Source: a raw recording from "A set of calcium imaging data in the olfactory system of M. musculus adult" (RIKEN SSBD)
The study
In vivo two-photon GCaMP imaging of the adult mouse olfactory system, from sensory neurons to mitral/tufted cells, comparing activity during nasal airflow (natural breathing, artificial sniffing or continuous flow) and during odors at several dilutions.

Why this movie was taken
It is one trial of a series pairing valeraldehyde or benzaldehyde (1:100) with periodic or continuous airflow; another trial has the same caption. This one is valeraldehyde, periodic airflow, one artificial sniff per 0.6 s (odor, dilution and airflow inferred from file labels). The cells are mitral/tufted cells, probably their dendrites in glomeruli (inferred); GCaMP variant not recorded. Both panels show the same 509 x 24 µm strip, 0.66 µm per displayed pixel. Top: GCaMP fluorescence (gray). Bottom: dF/F against the mean of 47-52 s: black no change, red +30%, yellow +80%, white +150% or more, blue -25%, cyan -50%; blurred by 4 µm, detector offset not subtracted. 207 frames, 0.106 s apart, each the mean of 3 scans, cover 47.0-68.8 s of a 76 s recording. Stimulus times are not recorded; onset near 54 s is inferred from sampled trials of the series. Motion and bleaching are not corrected.

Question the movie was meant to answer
Does fluorescence in this strip change with the airflow cycle or during the odor period, and if so where, when and in which direction?

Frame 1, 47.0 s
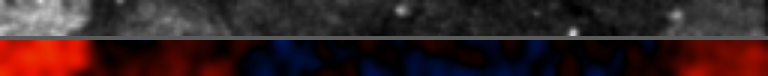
Mitral and tufted cells carry the olfactory bulb's output. Each typically sends one apical dendrite into a single glomerulus, where its tuft receives glutamate from sensory axons that all express the same odorant receptor, while periglomerular and short-axon cells shape that input by inhibition. GCaMP reports the calcium that enters as the dendrites depolarise and fire. In other work, olfactory sensory neurons respond to airflow pressure as well as odor, so each sniff can deliver a pulse of input even in clean air. Here an artificial sniff every 0.6 s should drive that rhythm, and valeraldehyde, probably from about 54 s, will test which glomeruli add excitation, are suppressed, or lose their airflow rhythm.

Before the expected odor, calcium is already unevenly raised. The brightest neuropil, a patch about 60 µm wide cut off by the strip's end and so probably part of one glomerulus, is roughly 30-40% above its own 47-52 s mean, and the rise stops at its edge. The neuropil at the opposite end is raised more weakly, its dim neighbour only slightly, and the tissue between is near or just below baseline. That confinement suggests glomerulus-specific input, perhaps a sniff-driven peak, but one frame cannot show a rhythm.

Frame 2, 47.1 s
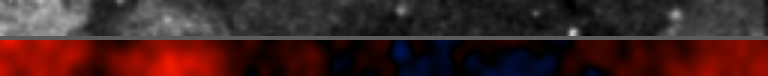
The two neighbouring patches of neuropil now move in opposite directions, which suggests that separate glomeruli receive or process the airflow drive at different phases. Within about 0.1 s, mitral/tufted dendrites in the dim neighbour go from barely above baseline to roughly 20-30% above it, over a region about 70 µm wide, a plausible size for one glomerulus. Calcium in the brightest patch meanwhile falls to roughly 20%, and the opposite end stays modestly raised.

The narrow gap between the two patches changes less, arguing against activity simply spreading from one to the other. Glomeruli could lag one another because their sensory axons fire at different times in the sniff, or because local inhibition delays or shortens their output; in other work, tufted cells typically fire earlier in the cycle than mitral cells [PMC7378796]. The stationary bright puncta make sideways movement an unlikely cause, but a small shift in depth remains possible, and only repetition every 0.6 s would tie this sequence to airflow.

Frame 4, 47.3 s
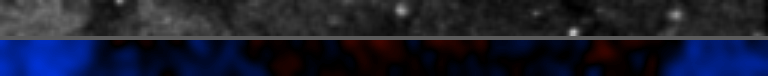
The mitral/tufted dendrites are now clearing the calcium from the preceding rise, and the glomeruli do so in sequence. The brightest neuropil falls first, reaching its mean by 47.2 s while its neighbour is still about 15% up. By 47.3 s the brightest patch is roughly 20% below its mean, the opposite end is somewhat less depressed, and the neighbour has only just dipped under. This supports the earlier idea of a lag of about one frame between the adjacent glomeruli.

Firing has probably paused between sniffs, letting pumps and exchangers remove calcium, perhaps helped by periglomerular inhibition. Because the reference averages over many cycles, a value below it may be only the trough of a rhythm, not suppression below rest. The tissue between barely changes and the puncta hold steady, arguing against a general brightness drop, though a depth shift remains possible. A renewed rise near 47.6 s would favour airflow.

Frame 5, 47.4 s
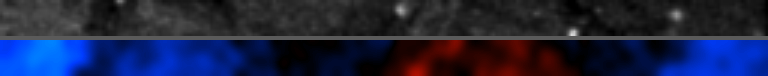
A third group of mitral/tufted dendrites, in the tissue between the two ends, now gains calcium while the others lose it, so the middle is not a passive follower of the outer glomeruli. A stretch about 120 µm wide, with sharp limits, rises to roughly 5-10% above its mean on average and to 15-20% in thin curved strands that look like dendrites, where only faint patches were raised at 47.3 s. Over the same step the brightest patch sinks to about 30% below its mean, its neighbour follows to about 15-20% below, again later and shallower, and the opposite end reaches about 20% below.

The middle cells may receive later sensory input, be released from inhibition as the other glomeruli fall silent, or simply have fired a brief spontaneous burst; the calcium signal alone cannot separate these. Opposite changes with puncta holding position argue against a uniform brightness drift, though a depth shift is not excluded. One rise cannot establish a phase: if airflow sets it, the middle should fall as the ends recover and rise again in later cycles.

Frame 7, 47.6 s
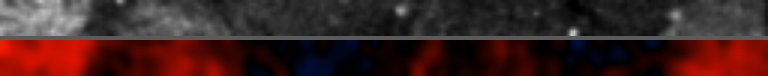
The outer glomeruli have begun a new excitatory volley about 0.6 s after the raised state at 47.0 s, the interval expected for an artificial sniff. In the brightest neuropil, mitral/tufted dendrites climb from about a third below their mean to slightly above it by 47.5 s, then to roughly 25-30% above. The opposite end follows closely, from about 20% below to about 20% above. The dim neighbour is still about 10% below at 47.5 s and reaches only about 10-20% above now, so its lag holds on the rise as well as the fall.

The brightest patch recovers in about 0.2 s what took about 0.4 s to lose, consistent with synchronised sensory input opening calcium channels quickly and slower pumping afterwards. The middle dendrites do not fall as an opposite-phase partner would: they stay about 5% above their mean, with the strands still raised, while the ends recover. That weakens the release-from-inhibition idea and fits a small burst with its own timing. One return supports airflow drive for the ends, but more cycles are needed to establish a rhythm; steady puncta make sideways motion unlikely.

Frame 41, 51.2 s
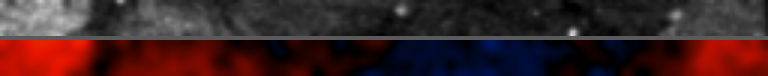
The outer glomeruli are still locked to the sniff rhythm, and no odor effect is expected yet. Six 0.6 s periods after 47.6 s they are again in their raised phase, which strongly supports airflow drive. In the brightest neuropil, mitral/tufted dendrites swing from about 30% above their mean to 30% below it over about 0.4 s, then rebound above it in a single 0.1 s step. That fits a synchronised burst of sensory input followed by slower calcium clearance and indicator decay. The opposite end recovers almost as promptly, while the dim neighbour is still about 15% below its mean when the brightest patch has already risen. Its lag therefore persists, at about 60 ms when averaged over cycles.

The middle dendrites rise only weakly and late in this cycle, by about 5%, then dip slightly. Their patch-wide burst of 47.4-47.9 s has not recurred, so it was probably spontaneous rather than a fixed phase of the sniff. This stable rhythm is the pre-odor reference. The puncta stay in place and keep nearly constant brightness through the cycle while the brightest neuropil swings by some 60 points, which argues against movement, in depth as well as sideways, as the main cause.

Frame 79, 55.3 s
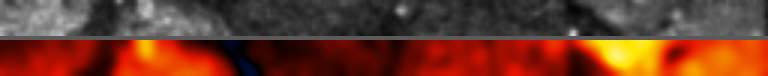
Odor-driven excitation has now been added to the sniff rhythm across the strip, very probably by valeraldehyde. Between 54.6 and 54.7 s the dim neighbour's mitral/tufted dendrites jump from near their mean to about 100% above it, then peak near 130% by 54.8-54.9 s. A wedge-shaped glomerulus beside the opposite end, barely modulated in clean air, is already up 20-30% at 54.6 s and exceeds 120%, so the odor had probably arrived by then. The brightest patch gains less, reaching 60-70%.

The middle responds as two parts, which peak at about 35% and 70% with a quiet gap between them, suggesting separate glomeruli with different receptor input. A roughly 10 µm spot in the neighbour peaks late and fades slowly, possibly a tufted-cell body or thick dendrite.

Calcium falls by 55.1 s, and the wedge, opposite end and brightest patch are rising again at 55.3 s, while the neighbour lags. The response is therefore still paced at the sniff interval, but from a higher trough. Quiet gaps and steady puncta argue against movement.

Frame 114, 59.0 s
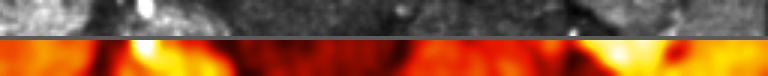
The odor response has settled into sustained, sniff-paced firing after a first second in which glomeruli diverged. The wedge's mitral/tufted dendrites still peak near 130% and the brightest patch near 60%, whereas the dim neighbour fell from about 130% to 80% within two sniffs and then held, probably through sensory adaptation or local inhibition. The middle part next to the neighbour instead built up, from 35% on the first odor sniff to about 90% at 55.5 s, before settling near 45-60%.

Odor has also reset timing. The neighbour now rises and peaks with the brightest patch, having lost its clean-air lag. In other work, mitral cells fire earlier in the sniff when odor drives them harder [PMC7378796]. The middle glomeruli still peak last, about 0.1 s later.

The higher trough did not last in the outer glomeruli: between sniffs the brightest patch falls to 15-20% below its mean, so its swing has grown from about 60 to nearly 80 points, and the neighbour returns to its mean.

Within the neighbour, the 10-15 µm spot reaches the 150% display limit, and its level between sniffs climbs from about 35% at 55.8 s to above 130% as surrounding neuropil empties, favouring a cell body, possibly tufted, accumulating calcium across sniffs.

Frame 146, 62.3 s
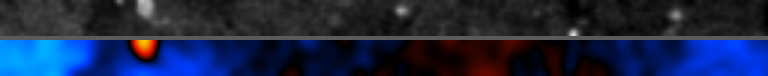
The odor-driven excitation has gone, probably because valeraldehyde was switched off, leaving mitral/tufted dendrites with a weakened sniff rhythm. The last strong volley peaks near 60.3 s. The next sniff, at 60.8 s, almost fails: the brightest patch gains only about 7 points from a falling level, then sinks to about 40% below its pre-odor mean. By now it swings between about 40% and 10% below that mean, roughly half its clean-air amplitude. Since its trough is only some 10 points deeper than before odor, the main loss is the excitatory peak. The sensory neurons may be adapted or their terminals depressed, with feedback inhibition or post-firing hyperpolarisation possibly contributing.

The opposite end again reaches its mean. The neighbour is weakly modulated and once more lags the brightest patch, so the odor's timing reset has reversed. The wedge is near or slightly below its mean, while part of the middle stays about 5% raised, arguing against uniform bleaching.

The spot in the neighbour has fallen from above 130% to about 60-75%, with small sniff pulses like those of the neuropil around it. This slow decline strengthens the reading of a cell body or thick dendrite clearing accumulated calcium, though continued firing could prolong it.

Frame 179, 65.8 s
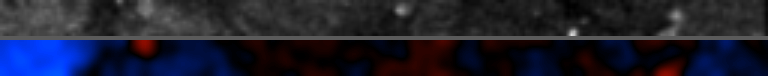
Airflow drive is recovering from its post-odor depression, at different rates in different glomeruli. In the brightest patch, mitral/tufted dendrites again jump about 35-40 points in one 0.1 s step, swinging from roughly 35% below their pre-odor mean to 5% above. That is about 70% of the clean-air amplitude, and the shortfall remains mainly in the peak. The opposite end peaks near 30%, above its clean-air pulse of about 20%, while the neighbour reaches only about 5% and still peaks later than the brightest patch.

Recovery in seconds weighs against bleaching and fits sensory neurons recovering from adaptation, or terminals from vesicle depletion or presynaptic inhibition. An opposite end that overshoots makes weaker airflow alone an unlikely cause.

The wedge itself stays near its mean. Beside it, a patch about 15 µm wide where the opposite end borders the wedge now pulses to 35-40%, against 10-15% in clean air, from a raised level. It may be a process or cell keeping an after-effect of odor, such as residual drive or rebound excitability, although it lies at the strip's edge, where small shifts matter most.

The spot has fallen from about 70% to 10-20%, consistent with slow calcium clearance; its slight pulsing may come from surrounding neuropil.

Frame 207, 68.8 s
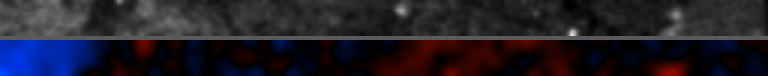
The strip has largely returned to its pre-odor, sniff-paced state, though recovery remains incomplete. In the brightest patch, mitral/tufted dendrites jump from about 35% below their pre-odor mean to near it in one 0.1 s step, peak about 15% above, then sink to 15-20% below within 0.2 s. That 50-point swing, up from about 40 at 65.8 s, is some 80-85% of the clean-air amplitude, and the peak is still what falls short. This favours waning sensory adaptation or terminal depression over bleaching.

The opposite end peaks at 20-25%, at or slightly above its clean-air level. The neighbour reaches only 5-15% and lags by about 70 ms on average, so its lag outlasted the odor. Part of the middle stays about 5% raised as the ends fall, again weak. The wedge stays near its mean, while the patch where the opposite end borders it still pulses to about 30%, an after-effect or residual odor.

The spot now dips below its mean with the surrounding neuropil between sniffs and pulses no more than it did in clean air, so its odor-accumulated calcium has probably cleared. Puncta that hold their place and nearly their brightness make airflow-linked depth movement an unlikely source of the rhythm.

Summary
Mitral/tufted dendrites in each glomerulus receive input from sensory axons sharing one receptor, so neighbouring patches can follow different drives. In clean air (47.0-54.5 s) the outer glomeruli pulsed every 0.6 s. The brightest swung some 60 points, its dim neighbour lagged by about 60 ms, and the middle was weak and late apart from one brief burst at 47.4-47.9 s. From about 54.6 s, valeraldehyde very probably added excitation paced at the sniff interval, for ten sniffs. The wedge and neighbour exceeded 120% and the brightest patch reached 60-70%. One middle part repeatedly reached 55-70% until about 60.4 s; the other rose to about 90% on the second sniff, then settled near 50%. The neighbour weakened to about 80% within two sniffs and lost its lag, while a probable cell body accumulated calcium. The first sniff after odor, at 60.8 s, almost failed in the brightest patch. Its airflow swing was about half of normal by 62.3 s and 80-85% by 68.8 s, which fits waning sensory adaptation or terminal depression better than bleaching.

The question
Yes, clearly for where, when and in which direction, less so for cause. Airflow modulates both ends and the dim neighbour, rising and falling around their means (47.0, 47.4, 47.6, 51.2 s). A trial of the series with continuous airflow lacks this rhythm before odor, so it depends on pulsed flow. During the presumed odor, from about 54.6 to 60.5 s, fluorescence rises in the wedge, neighbour, brightest patch and both parts of the middle, still in 0.6 s pulses (55.3, 59.0 s; kymograph), and is back near baseline in the middle by about 61 s. Pulses persist during odor under continuous airflow too, where odor itself may be pulsed, so pacing during odor need not come from airflow alone. Afterwards the outer glomeruli fall below their pre-odor means (62.3 s); the brightest patch and neighbour recover incompletely, while the opposite end overshoots (65.8, 68.8 s). Stationary puncta of nearly constant brightness argue against movement. Stimulus times are unrecorded, and the unsubtracted detector offset makes amplitudes hard to compare between glomeruli.

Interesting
1. Odor leaves the brightest glomerulus with a weakened airflow pulse that recovers over seconds, mainly in its peak. The other trial with the same caption does the same. Sensory adaptation, terminal depression or presynaptic inhibition could each do this; in other work, a smaller odor response after prolonged odor was traced to adaptation in the sensory neurons [PMC4585128]. I am sure of the change, unsure of the cause. Imaging sensory terminals in the same glomeruli, with and without GABA-B blockade, would help separate them.

2. A patch about 15 µm wide, where the opposite end borders the wedge, pulses to 10-15% in clean air but to 30-40% from about 63 s onward, while the wedge itself stays near its mean. This could be rebound excitability or residual drive in one cell or process. It recurs in the matching trial, so I am fairly sure it is real, but it is cut by the strip's edge. A taller field, blank trials and photoionisation monitoring of odor would test it.

3. The neighbour lags the brightest patch by about 60 ms in clean air, by nothing during odor, and by about 70 ms afterwards, in both matching trials. In other work, mitral cells fire earlier in the sniff when odor drives them harder [PMC7378796]. I am fairly sure of the shift, though it is shorter than one frame and rests on averaging over sniffs. Faster line scans across odor dilutions, aligned to recorded sniff times, would test whether the lag shortens with concentration.

